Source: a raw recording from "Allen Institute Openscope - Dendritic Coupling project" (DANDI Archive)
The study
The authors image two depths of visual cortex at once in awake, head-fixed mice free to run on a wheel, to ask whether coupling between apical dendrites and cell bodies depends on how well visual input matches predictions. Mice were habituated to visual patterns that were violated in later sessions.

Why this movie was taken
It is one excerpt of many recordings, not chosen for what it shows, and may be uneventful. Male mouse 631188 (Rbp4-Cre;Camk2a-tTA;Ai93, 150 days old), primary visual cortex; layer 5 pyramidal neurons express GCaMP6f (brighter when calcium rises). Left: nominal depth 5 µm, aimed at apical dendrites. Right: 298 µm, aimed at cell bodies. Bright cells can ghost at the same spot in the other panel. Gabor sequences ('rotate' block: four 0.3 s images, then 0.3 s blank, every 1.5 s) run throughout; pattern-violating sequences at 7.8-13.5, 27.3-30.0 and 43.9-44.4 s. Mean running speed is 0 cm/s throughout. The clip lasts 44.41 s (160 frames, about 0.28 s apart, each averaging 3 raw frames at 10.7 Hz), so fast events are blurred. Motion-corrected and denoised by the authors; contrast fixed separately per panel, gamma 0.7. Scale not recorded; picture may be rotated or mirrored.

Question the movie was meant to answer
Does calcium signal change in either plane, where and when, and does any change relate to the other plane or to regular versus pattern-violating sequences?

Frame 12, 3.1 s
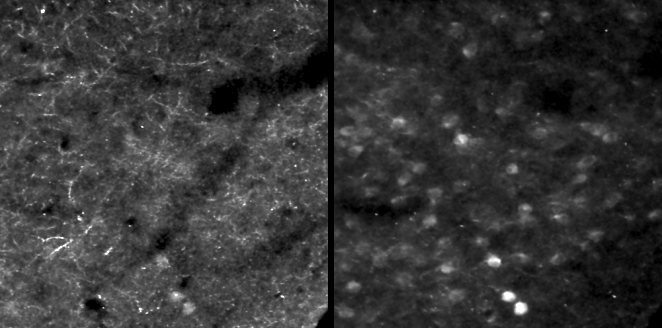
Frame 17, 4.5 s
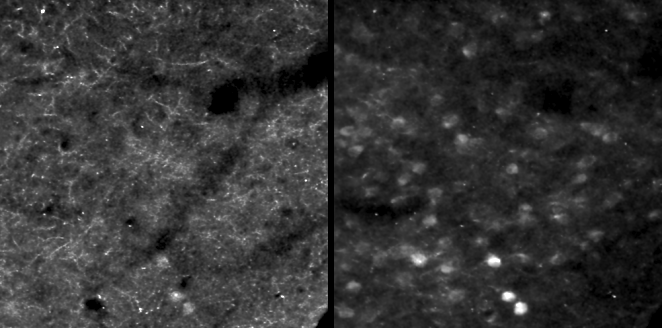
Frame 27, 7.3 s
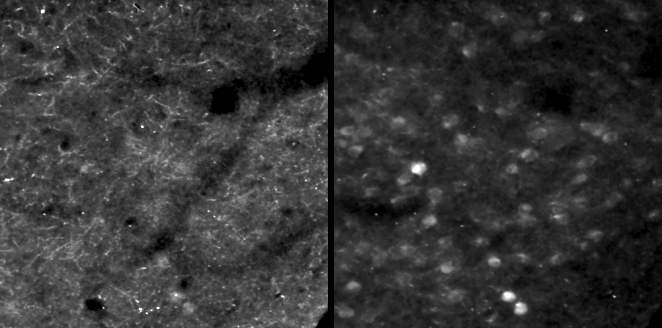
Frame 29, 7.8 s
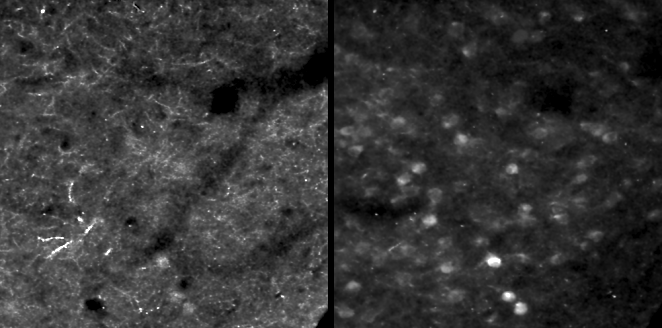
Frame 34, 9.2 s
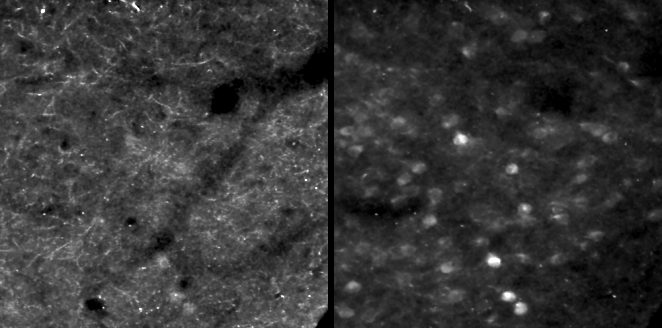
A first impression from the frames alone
The same soma bursts with and without the same branches: candidate gated invasion of the tuft. The branches light in one repeated pattern at 3.1-3.9 and 7.8-8.4 s, and this soma is the only one that rises strongly both times. Its strong flare at 1.7-2.0 s leaves them almost dark. The branches lie fairly close to the soma laterally, which makes a parent relation plausible. Known physiology allows low-frequency spikes to fade and fast bursts or coincident tuft input to trigger tuft calcium. The 2.0 s miss, about a second before the first success, could show gating that changes within a second. No trunk is visible.

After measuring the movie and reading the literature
Matching dendrites nearly skip one cell-body flare
One deep cell body brightened three times in ten seconds, and a set of thin surface branches that may be its own (this was not traced) lit strongly for two of those three flares and only about a tenth as much for the other.

Layer 5 pyramidal cells send a tuft of thin branches to the cortical surface, and it matters whether firing at the cell body reaches it. The first reader saw one soma flare three times while nearby branches lit for only two, and proposed gated invasion of the tuft.

The decisive tests, tracing the trunk and counting coincidences over the session, cannot be run here. A chance test on this clip did not prove the pairing: when event times are shifted, some soma matches both strong branch events in 26% of cases and all three in 13%. Under one criterion this soma is the only match of 90; under a looser one it is one of two of 77.

The observation itself holds. Six branch segments light in the same pattern at 3.1-3.9 and 7.8-8.4 s (map correlation 0.82), rising 159 and 149 units. At the soma's first flare they rise 17, about 11%. So strong recruitment is 2 of 3 flares, and the third is attenuated, not silent. That small rise is unusual in space and time, yet the branches ramp slightly before the soma flares, so part of it may be that ramp.

Display clipping makes the soma flares look more alike than they are, with up to 73% of pixels saturated. Unclipped pixels put the first flare lowest, 359 against 410 (605 above original rest) and 550. The branch deficit is larger than any soma measure, as supralinear recruitment would give, but weaker or slower spiking is enough. A gate switching within a second is untested. Surprise did not trigger the strong events: one lies in regular sequences and the other begins just before 7.8 s. Averaging three raw frames blurs onsets, so the 0.1-0.15 s branch lead means little; denoising could smear the weak response but not create a tenfold difference between flares.

One of five other movies, from the same mouse, has a similar candidate: a soma rising 1262, 932 and 477 with branches rising 147, 8 and 93. Clipping does not explain it, but chance pairing again reaches 32%. Another candidate failed and three movies were not testable.

The biology is known. Francioni et al. (PMC6974354) found in V1 layer 5 that almost all tuft events appear in the soma while about 40% of somatic events fade before the tuft, mostly small, some large. The record gives no result, and I found no paper for this dataset. What remains is one unverified example of a known asymmetry.

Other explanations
1) Branches belong to another cell, co-active by chance or shared visual drive (about 40%). For: no trunk; chance matches are common (26% and 13%); a second soma passes the looser criterion; 98.6% of tuft events having somatic partners does not say which soma. Against: simultaneous weak third rise.
2) Amplitude only: e1 is smaller and indicator or dendrite response is supralinear, with no change of state (included in the best explanation; not separable). For: 359 vs 410-605 and ghost 35 vs 105-137. Against: branch deficit exceeds all soma proxies.
3) The weak e1 branch signal is a slow ramp or denoiser smear from e2 (about 20% for that weak signal; it would leave the near-miss itself intact, even stronger). For: ramp before the soma flare. Against: frames 25-27, just before e3, show no such rise (+1.8, p=0.33).
4) Crosstalk (under 3%): shapes and places differ; crosstalk copies sit at identical spots.
5) Focus or movement (under 3%): background little changed.
6) Surprise gating (under 5%): timing excludes it for both strong events.

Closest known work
Nearest, opened in passages: PMC6974354, Francioni et al. 2019. Same: V1 layer 5, awake mice; almost all tuft events appear in soma, about 40% of somatic events are lost before the tuft, mostly small but also some relatively large ones; low-frequency spikes fade, fast bursts or strong tuft input couple. Differs: sparse labelling, z-stack for reconstruction, mainly GCaMP6s. Left as new here: nothing general; only one unverified example with Gabor sequences. It quotes Beaulieu-Laroche et al. 2019 (not opened) as 73.4% of somatic events paired.
PMC10860604 (opened): related stimuli, separate cells.
PMC4358988 (abstract opening only): bursting as coincidence detection.
PMC13537764 (abstract opening only): tuft versus soma, frontal cortex.

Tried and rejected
Loose automated branch detection gave spurious frame-wide events. The stricter version matched the target branches to their own crosstalk copy (57,249), so the target soma was hand-placed after a check. In the main movie, soma (97,220) with branches at (10,219) failed (no shared map). rec_15983978 failed: map correlation -0.04 overall and 0.11 locally, and one of three segments does light at the supposed miss (49 vs 64 and 53). Soma reconstruction from the ghost was unreliable. Branch lead is below the frame interval. The circular-shift null in a check (0 of 154) asked only about one preselected soma; the all-somata test in a check replaces it.

